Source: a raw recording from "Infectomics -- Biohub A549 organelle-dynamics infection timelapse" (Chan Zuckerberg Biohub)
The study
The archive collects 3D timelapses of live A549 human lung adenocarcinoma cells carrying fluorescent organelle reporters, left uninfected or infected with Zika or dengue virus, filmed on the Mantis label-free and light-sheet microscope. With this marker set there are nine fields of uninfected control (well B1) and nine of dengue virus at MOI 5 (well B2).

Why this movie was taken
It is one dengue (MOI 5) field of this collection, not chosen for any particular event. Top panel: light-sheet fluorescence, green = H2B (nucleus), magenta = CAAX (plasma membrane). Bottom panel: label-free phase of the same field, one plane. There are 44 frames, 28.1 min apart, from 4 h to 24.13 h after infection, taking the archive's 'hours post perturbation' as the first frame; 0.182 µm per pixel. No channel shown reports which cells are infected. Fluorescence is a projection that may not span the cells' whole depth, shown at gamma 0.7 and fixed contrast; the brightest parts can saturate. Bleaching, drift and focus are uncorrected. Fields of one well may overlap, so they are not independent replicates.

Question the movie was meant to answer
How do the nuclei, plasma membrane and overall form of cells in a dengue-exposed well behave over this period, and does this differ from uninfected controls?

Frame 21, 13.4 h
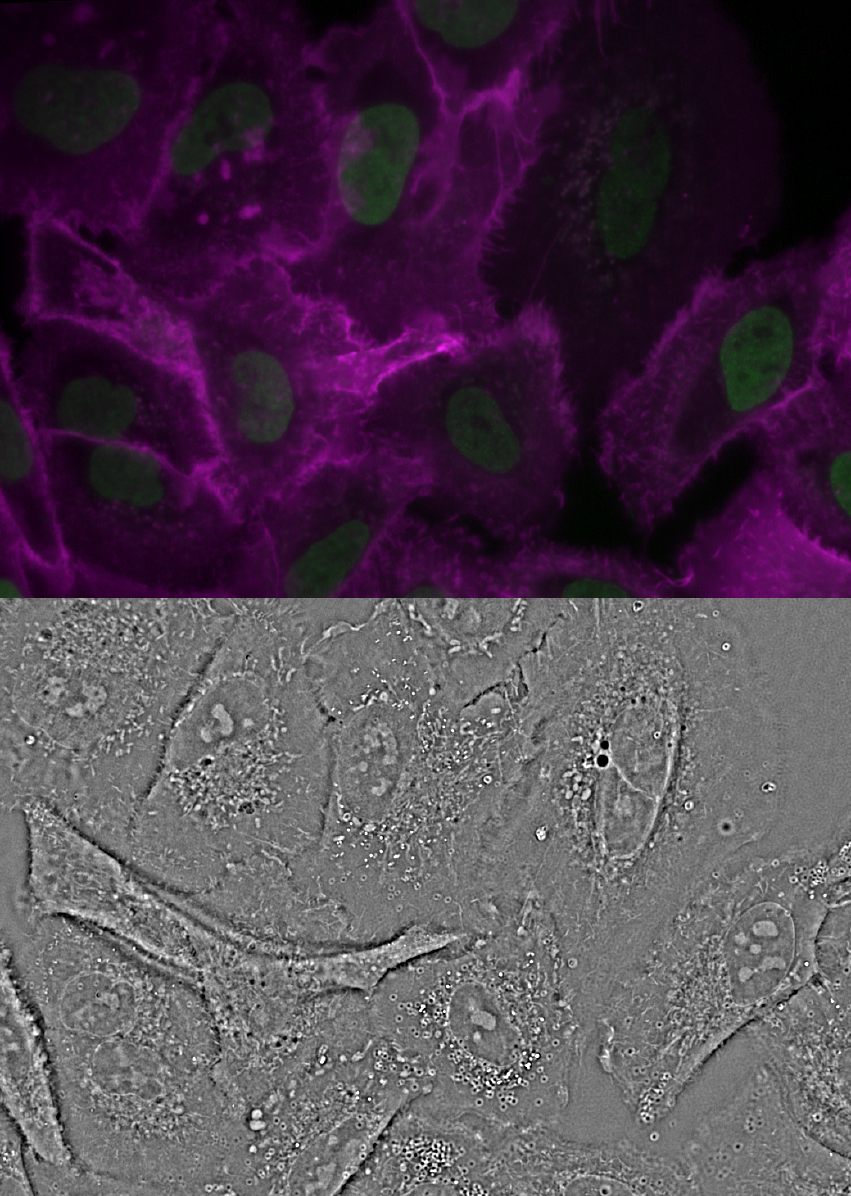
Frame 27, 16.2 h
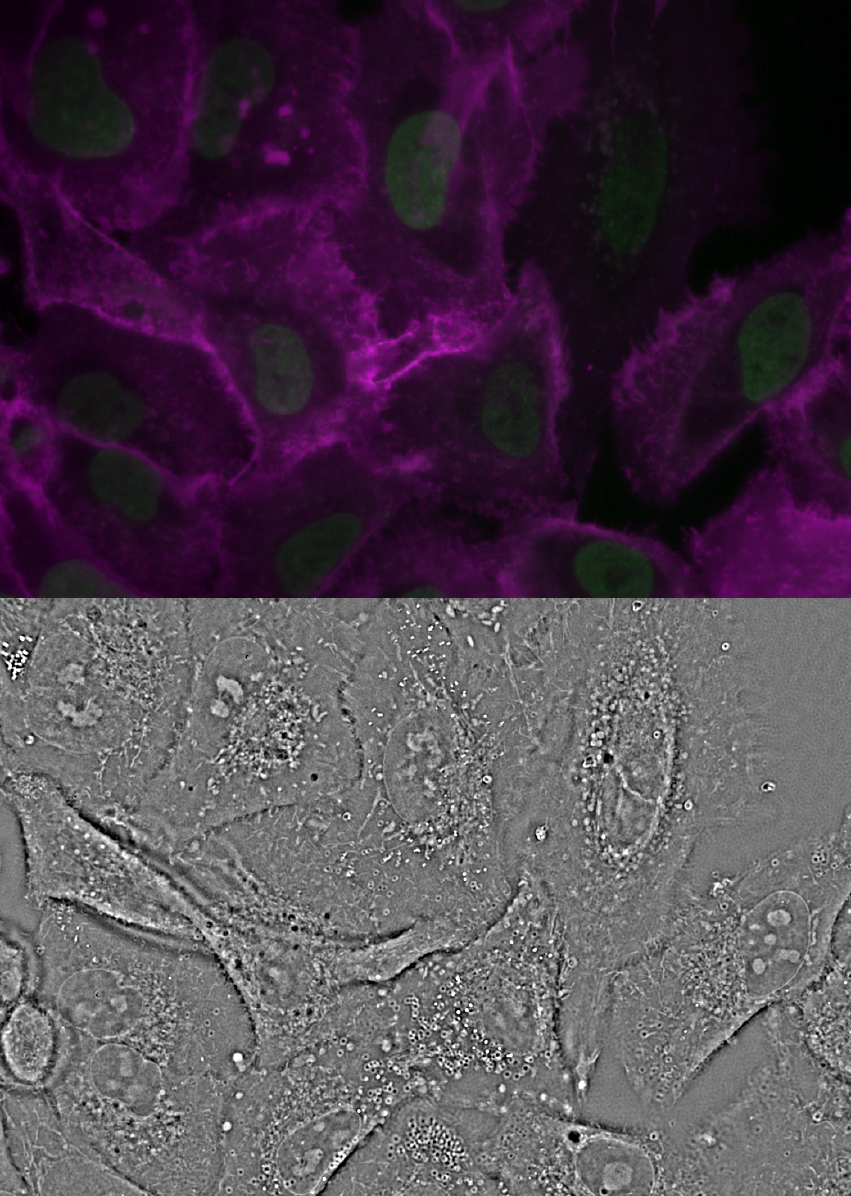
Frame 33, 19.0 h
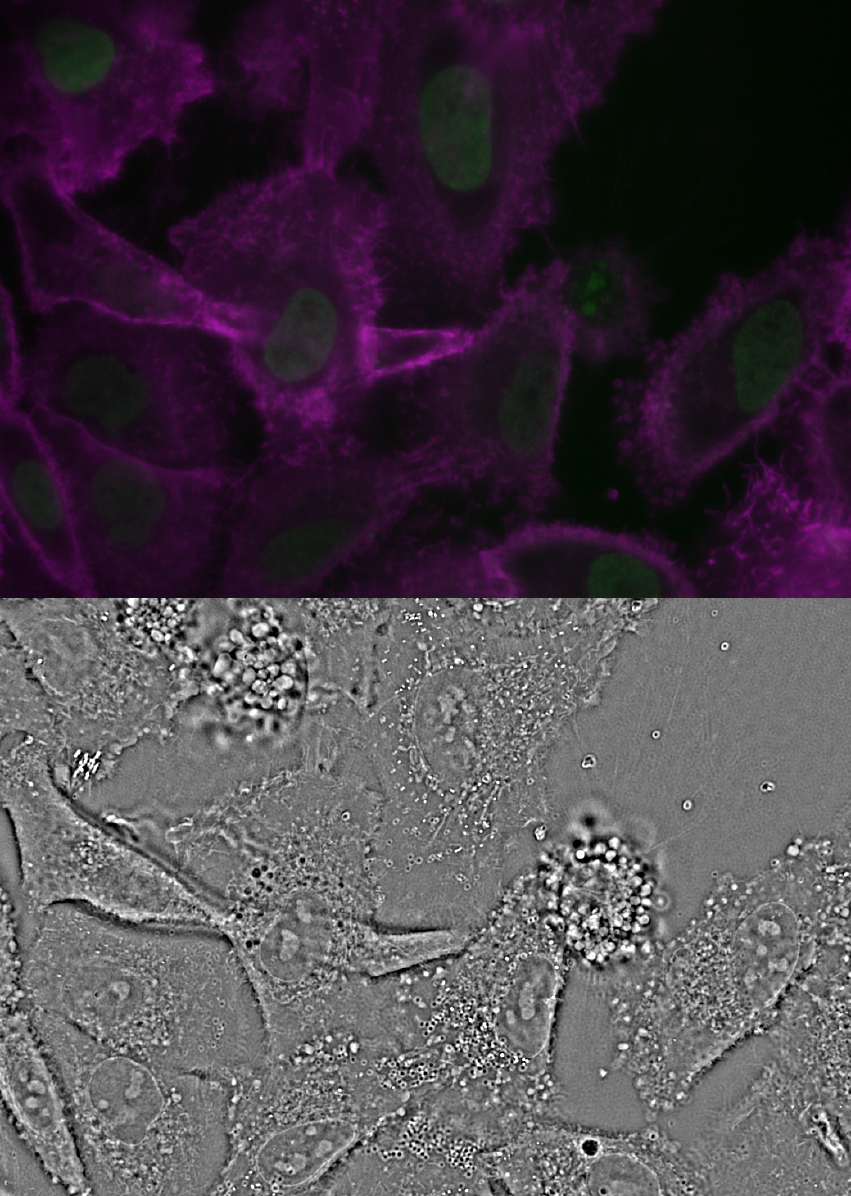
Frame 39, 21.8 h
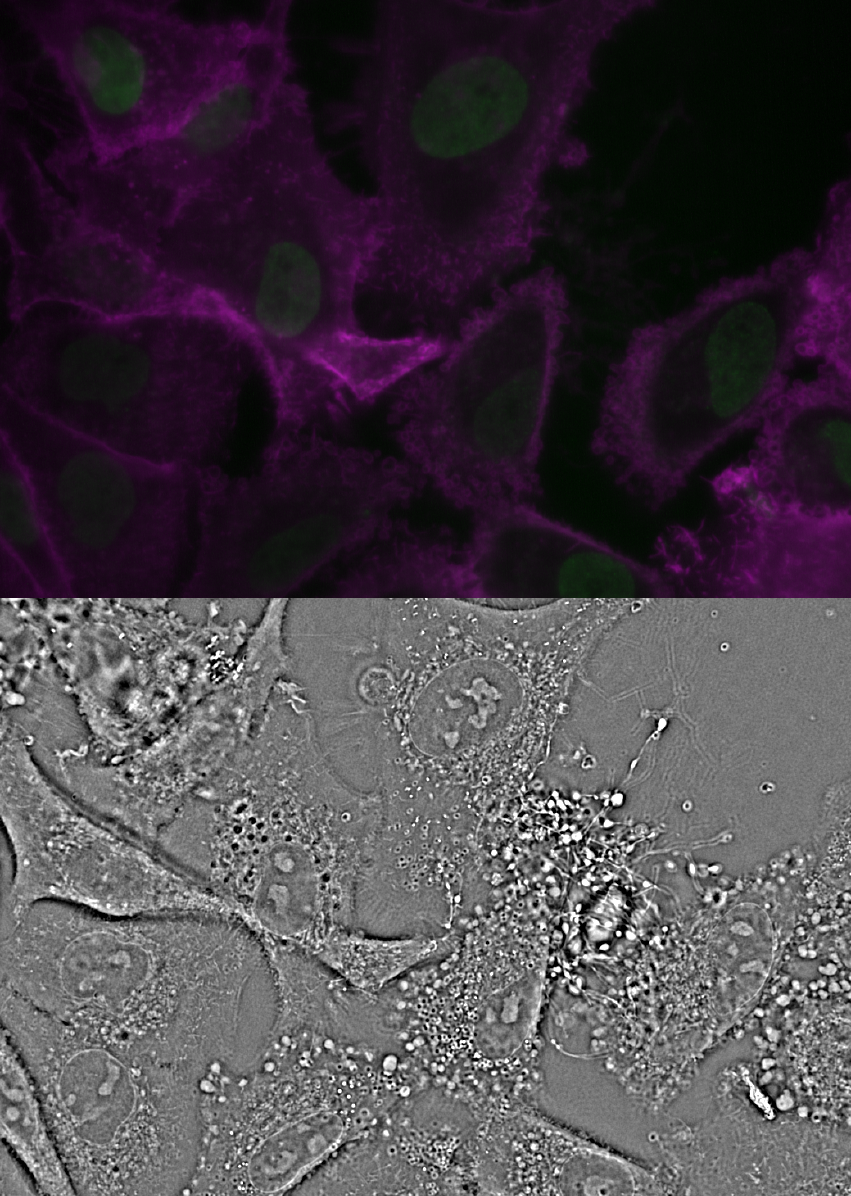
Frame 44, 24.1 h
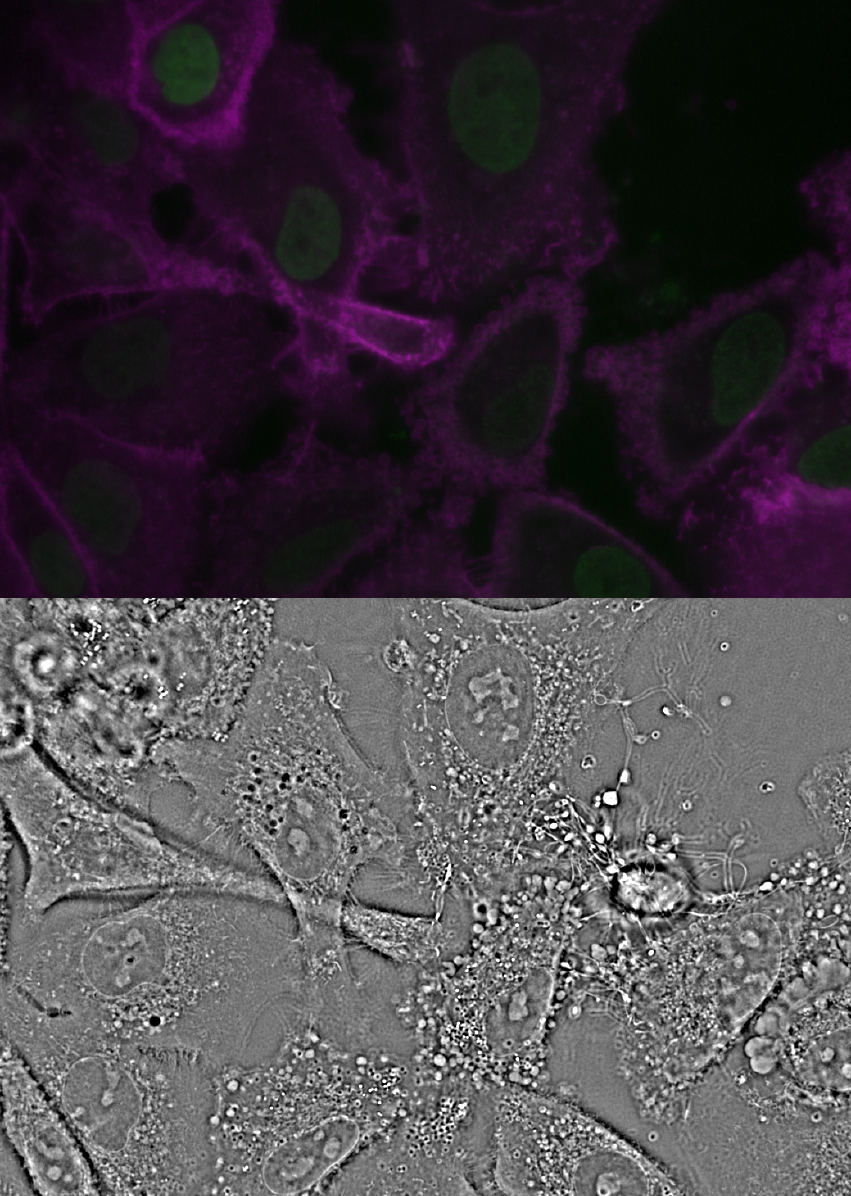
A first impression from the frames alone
Large dark droplets multiply in a cell that survives and goes on crawling. Seen: a few dark droplets in phase become about ten or more large ones by 20 h and stay around the nucleus while the cell migrates to 24.1 h. The rise starts before the neighbours die. Established: dengue is known to alter lipid droplets and lipophagy. Inference: these may be lipid droplets or vacuoles. The early start makes uptake of the later corpses an unlikely sole cause.

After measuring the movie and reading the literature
Dark droplets multiply in one crawling cell
One crawling cell in a dengue-exposed well goes from one or two to more than twenty dark round droplets around its nucleus in 20 hours, but dark droplets also grow in at least one uninfected cell, so this movie cannot tie the change to the virus.

What could not be tested comes first: no channel shows infection, no stain shows what the droplets are, only one phase plane is given, and there is one well per condition. The count below concerns one cell.

That cell is real and easily followed. Its nucleus lies partly under a spindle cell until about 15 h, then travels up the field and is intact at 24.1 h. Dark round bodies gather around the nucleus: 1-3 within 11 µm at 4-6.8 h, 10-14 at 13.4-15.7 h, 19-27 after 20.4 h, with larger ones rising from 0-3 to 6-13. The rise begins at about 7-13 h, earlier than reported and before the first corpses seen in this field at 18.5 h, so eating those cannot have started it.

Focus speaks partly against the finding. The cell comes into sharper view until about 17 h, and the count follows nucleolar contrast (correlation 0.81). After 16.6 h contrast is level while the count doubles. The late growth is therefore probably real; how much of the early growth is focus remains open. The fluorescence projection did not produce it, since the spots are measured in phase.

Is it dengue? Up to 16.6 h, cells with ten or more dark spots are about equally rare: 3 of 34 nuclei in three dengue fields and 3 of 47 in three control fields at frame 24, 3 of 42 and 3 of 54 at frame 28. One control cell, followed by its nucleus, goes from 5-10 spots to 16-29, with bodies up to 1.5-2.0 µm, larger than the target's 1.0-1.45 µm. But it is a compact, blebby, stationary cell, it starts higher, and some of its spots are cell edges. It shows that dark bodies can grow without virus; it does not show that a spread, crawling control cell does what the target did. A second control field has a cell with still larger bodies that later shrink, its onset unseen. Late counts per nucleus ran higher in the dengue fields, but few nuclei remained and debris was counted. So a dengue effect is neither supported nor excluded.

Identity is inferred. Nucleoli are bright, so dark suggests watery vacuoles, but lipid can invert in a single plane. No membrane-marker rim was found, a weak test.

Droplet increases after dengue are published at population level in stained cells (PMC8280141; PMC2760139). What is left as new is a single live time course. Ordinary variation between cells, needing no virus, is the best reading at about 65%; dengue is about 20%.

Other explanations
1. Dengue-driven lipid droplet induction in this cell, about 20%. For: published in other cell types; late spot medians higher in dengue fields (contaminated). Against: growth in a control cell, equal rarity of droplet-rich cells up to 16.6 h, most cells in the same field stay at a median of 1-3 spots up to frame 28. Untested: whether this cell is infected.
2. Focus, plane or overlap effect as the main cause, about 10%. For: correlation with nucleolar contrast 0.81. Against: count doubles after the proxy levels at 16.6 h; mitochondria are sharp at frames 5-13 in the same cell without the dark bodies.
3. Uptake of dead-cell material as the sole cause, about 5%. Against: onset precedes the first corpses seen in this field at 18.5 h; debris from outside the field is not excluded and corpses may add to the late rise.
4. Imaging stress or ageing medium, common to both wells, is a possible cause within the best explanation; no unimaged cells to test it.

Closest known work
PMC8280141 (opened, passages), nearest: DENV, ZIKV, IAV and HSV-1 raise lipid droplet number at 8 h, transiently; 5.3-fold with DENV at MOI 5 in astrocytes; droplet number varies greatly between cells. Same: droplets rise within hours. Differs: stained, fixed populations against mock.
PMC2760139 (opened, passages): about 3-fold more droplets in DENV-infected BHK cells at 48 h; notes droplets in normal cells.
PMC8404386 (opened, passages): commentary proposing droplet rise in uninfected bystanders through interferon.
PMC11166935 (opened, passages): live label-free tracking of droplets in SARS-CoV-2 infection; droplets identified by high refractive index.
PMC6922317 (opened, passages): live label-free growth of droplets and of drug-induced late endocytic bodies.
Seen in search only, not opened: PMC5365115, PMC7662613, PMC11051834, PMC8122965.
Left as new: only a live unstained time course of one crawling A549 cell, of unknown infection state and unknown droplet identity.

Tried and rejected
Field-wide scoring with a texture filter was discarded because it removed the known positive cell. Cluster ranking without it caught corpses and dark edges. Per-nucleus scoring finds the target, but splits some nuclei, loses dim ones late and counts some edges; a check skips border cells and its printout was cut in the last control. In field_B_2_000002 one object scores 12-22 at frames 8, 12, 16 and 28; I did not resolve whether it is a cell or the debris clump there. A second control cell (field_B_1_000000, right edge) was lost after frame 25 and is not counted. CAAX rim test: no rim (0.960 centre/mean against 0.958 at random sites, SEM 0.012, 66 detections with repeats), weak because the fluorescence is a projection.
My earlier draft called the control cell 'nearly the same' and compared different search radii; with one radius and the overlay that was too strong and is withdrawn.

